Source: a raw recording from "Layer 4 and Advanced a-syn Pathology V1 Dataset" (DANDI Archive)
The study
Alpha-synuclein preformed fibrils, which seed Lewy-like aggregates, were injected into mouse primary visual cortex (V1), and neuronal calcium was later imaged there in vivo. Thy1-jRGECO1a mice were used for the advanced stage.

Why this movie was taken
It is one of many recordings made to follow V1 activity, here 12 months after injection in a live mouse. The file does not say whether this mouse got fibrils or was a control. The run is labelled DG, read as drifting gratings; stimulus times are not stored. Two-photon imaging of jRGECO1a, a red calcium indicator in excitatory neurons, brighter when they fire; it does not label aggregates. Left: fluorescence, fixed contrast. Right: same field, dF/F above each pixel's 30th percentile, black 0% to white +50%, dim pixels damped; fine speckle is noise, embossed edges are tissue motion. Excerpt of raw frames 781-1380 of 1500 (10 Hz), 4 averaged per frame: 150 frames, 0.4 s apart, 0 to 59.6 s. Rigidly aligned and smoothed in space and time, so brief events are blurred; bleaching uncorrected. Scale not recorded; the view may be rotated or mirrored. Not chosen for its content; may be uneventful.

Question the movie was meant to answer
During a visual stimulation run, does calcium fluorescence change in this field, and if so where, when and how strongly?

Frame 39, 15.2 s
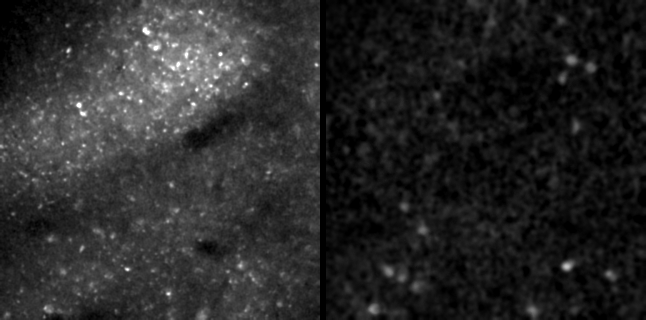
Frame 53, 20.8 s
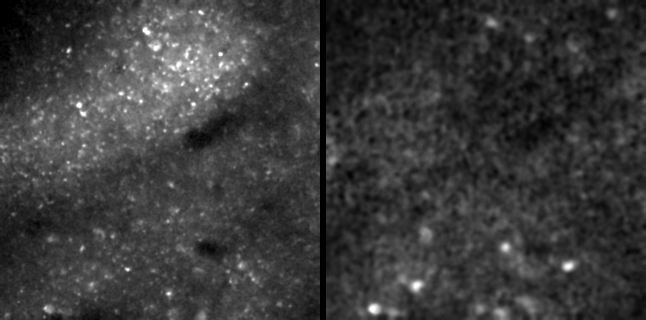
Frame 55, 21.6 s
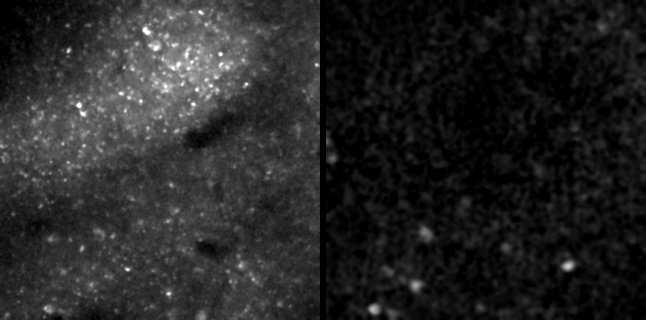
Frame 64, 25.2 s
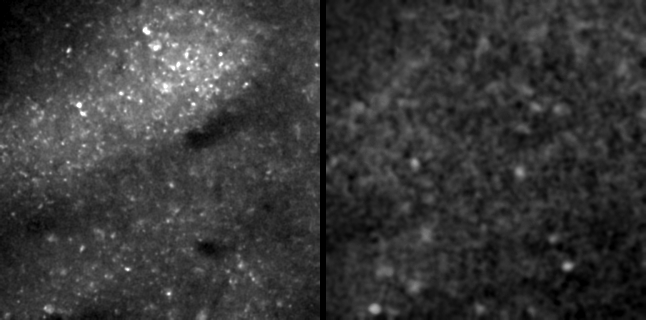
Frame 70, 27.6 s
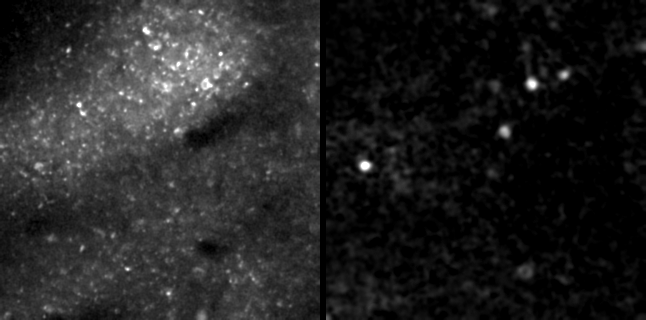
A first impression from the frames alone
One structure stays active for about 14 s across several field-wide lapses, then returns. Frames: the structure is raised from about 12.8 to 27.2 s. It stays visible when the diffuse signal is at or below baseline (16.8, 21.6 and 23.6 s), then rebuilds from 50.4 s to a peak near 55 s. A rounded profile brightens there beside unchanged puncta. Established: jRGECO1a halves within tenths of a second, so a plateau this long needs continued calcium entry or impaired clearance. Inference: if the roughly 4 s background cycle reflects stimulus trials, this cell stays active through three or more of them, which a sharply tuned grating response would not do. Tonic firing, locomotion or arousal drive, hyperexcitability and disturbed calcium handling all remain possible. A control mouse could show the same.

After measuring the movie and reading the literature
Long-active spot belongs to a small co-active group
In a living mouse's visual cortex one cell-like spot stays bright for about 14 seconds and returns about 23 seconds later, and 7 of the 72 other active spots are raised in the same two periods, so it looks like part of a shared bout of activity; what drives the bout is not known.

What cannot be tested comes first: there is no running, pupil, stimulus or treatment record, so cause and disease relevance are open.

The observation is sound. A rounded spot in the dimmer tissue rises at about 13 s, stays 14-56% above rest until 27 s, is quiet for over 20 s, then climbs from 50 s to +84% at 55 s. Its corrected minimum in the long epoch, 0.154, exceeds its quiet maximum, 0.060. Lobe positions coincide, the texture around it is unchanged, and 31 of 31 nearby static puncta stay between 0.93 and 1.06 of rest. It was also raised in the first five seconds.

The lone-cell framing is wrong. Seven of 72 other active sites rise in both epochs, against shift-null maxima of 3 and 5 and 1 of 566 static puncta. The strongest is about 200 px away (r=0.88). Most sites, 65 of 72, do not qualify, and 16 are negatively related, so this is a small group, not the field. Its partners are weaker: only 1 of 70 sites lasts 8 s or more, and such runs occur at 0 of 238 sites in four other movies; a fifth has a different, slowly decaying spot. Distant co-active pairs are in excess elsewhere, marginally in one movie and with field gain not removed.

Thy1-jRGECO1a halves in 110-180 ms in V1, so a plateau needs continued calcium entry. Both epoch ends fall to half in 0.8 s; the second reaches a tenth in 1.2 s but the first takes 2.8 s, and the opening event fades gradually. Poor clearance is therefore unlikely, not excluded. PFF-seeded cortex showed unaltered kinetics elsewhere.

I tested whether the lobes follow the field-wide fluctuation. In epoch 1 they do (r=0.82), but not in epoch 2 (0.32) or the opening seconds (-0.77), and partner B does so weakly (0.33). That claim is dropped. The fluctuation is a near-uniform 4-5% change with a weak period, so counting it as trials, and calling the cell untuned, is unjustified.

Processing could merge separate transients into a smooth plateau, but could not make seven sites share two epochs. The likeliest account is a known kind of V1 ensemble (nearest opened paper PMC8376248) under shared drive, perhaps running; the drive is inferred. One layer 5 cell seen at several branches remains possible. Nothing here indicates alpha-synuclein pathology, and no source paper was found. Interest is low.

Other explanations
1. Impaired clearance or damaged cell: about 4%. Both ends halve in 0.8 s, but the first has a slower tail.
2. Cell-intrinsic tonic hyperactivity from alpha-synuclein: about 5%. Seven distant partners share the epochs; treatment unknown.
3. Abnormal network synchrony from pathology: about 8%. Not excludable; no known controls.
4. Branches of one layer 5 tuft: about 6%. Sibling branches correlate at r=0.92 (PMC6974354); the 7 partners span about 57-215 px and the three measured dF profiles are 7-8 px across, which argues against it, but there is no scale.
5. Neuropil, drift, focus or neighbours taking turns: <2%.
6. Successive grating trials: part of the leading account. The first reader's 4 s trial cycle is not supported: autocorrelation about 0.2, and a near-uniform 4-5% change that includes the vessel shadows.

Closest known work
Nearest: PMC8376248 (opened at passages): co-active ensembles in layer 2/3 visual cortex of awake GCaMP6 mice, spontaneous and grating-evoked, stable ensembles active about 75 s per session. Same: distant V1 cells recurring together. Differs: no PFF; ~14 s single-cell epochs not seen in the passages read. Left as new: only one example in a jRGECO1a mouse of a PFF study, of unknown treatment.
PMC5030095 (opened at passages): 47% of V1 excitatory cells locomotion-responsive during visual stimulation; possible drive, unrecorded here.
PMC6181368 (opened at passages): Thy1-jRGECO1a half-decay 110-180 ms in V1; implies continued input.
PMC8643497 (opened at passages): striatal PFF seeding, larger transients, unaltered kinetics; cites slower decay in an overexpressor.
PMC6974354 (opened at passages): correlated layer 5 tuft branches.
PMC11733020 (abstract only): hyperexcitable aggregate-bearing motor cortex neurons after PFF.

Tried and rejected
Neuropil leak: annulus r=0.30, plateau survives subtraction. Drift, focus, neighbours alternating: a check. Chance co-activity: shift nulls, leave-one-epoch-out, static puncta. Slow clearance: both ends halve in 0.8 s, with the slower tail of the first end noted. Field fluctuation as trials: weak period, uniform gain. Lobe locking to the field: did not generalise, withdrawn. Same cell in 478: fine alignment too weak.

Averaging and excerpting: they could not create the raised level or the shared epochs, which are absent from static puncta. But 4-frame averaging plus 1-2-1 smoothing would merge transients less than about a second apart, so the continuity of the plateau may be produced by processing. The clip cuts the first event and holds only 60 of 150 s. The right panel saturates at 55 s; the left does not.

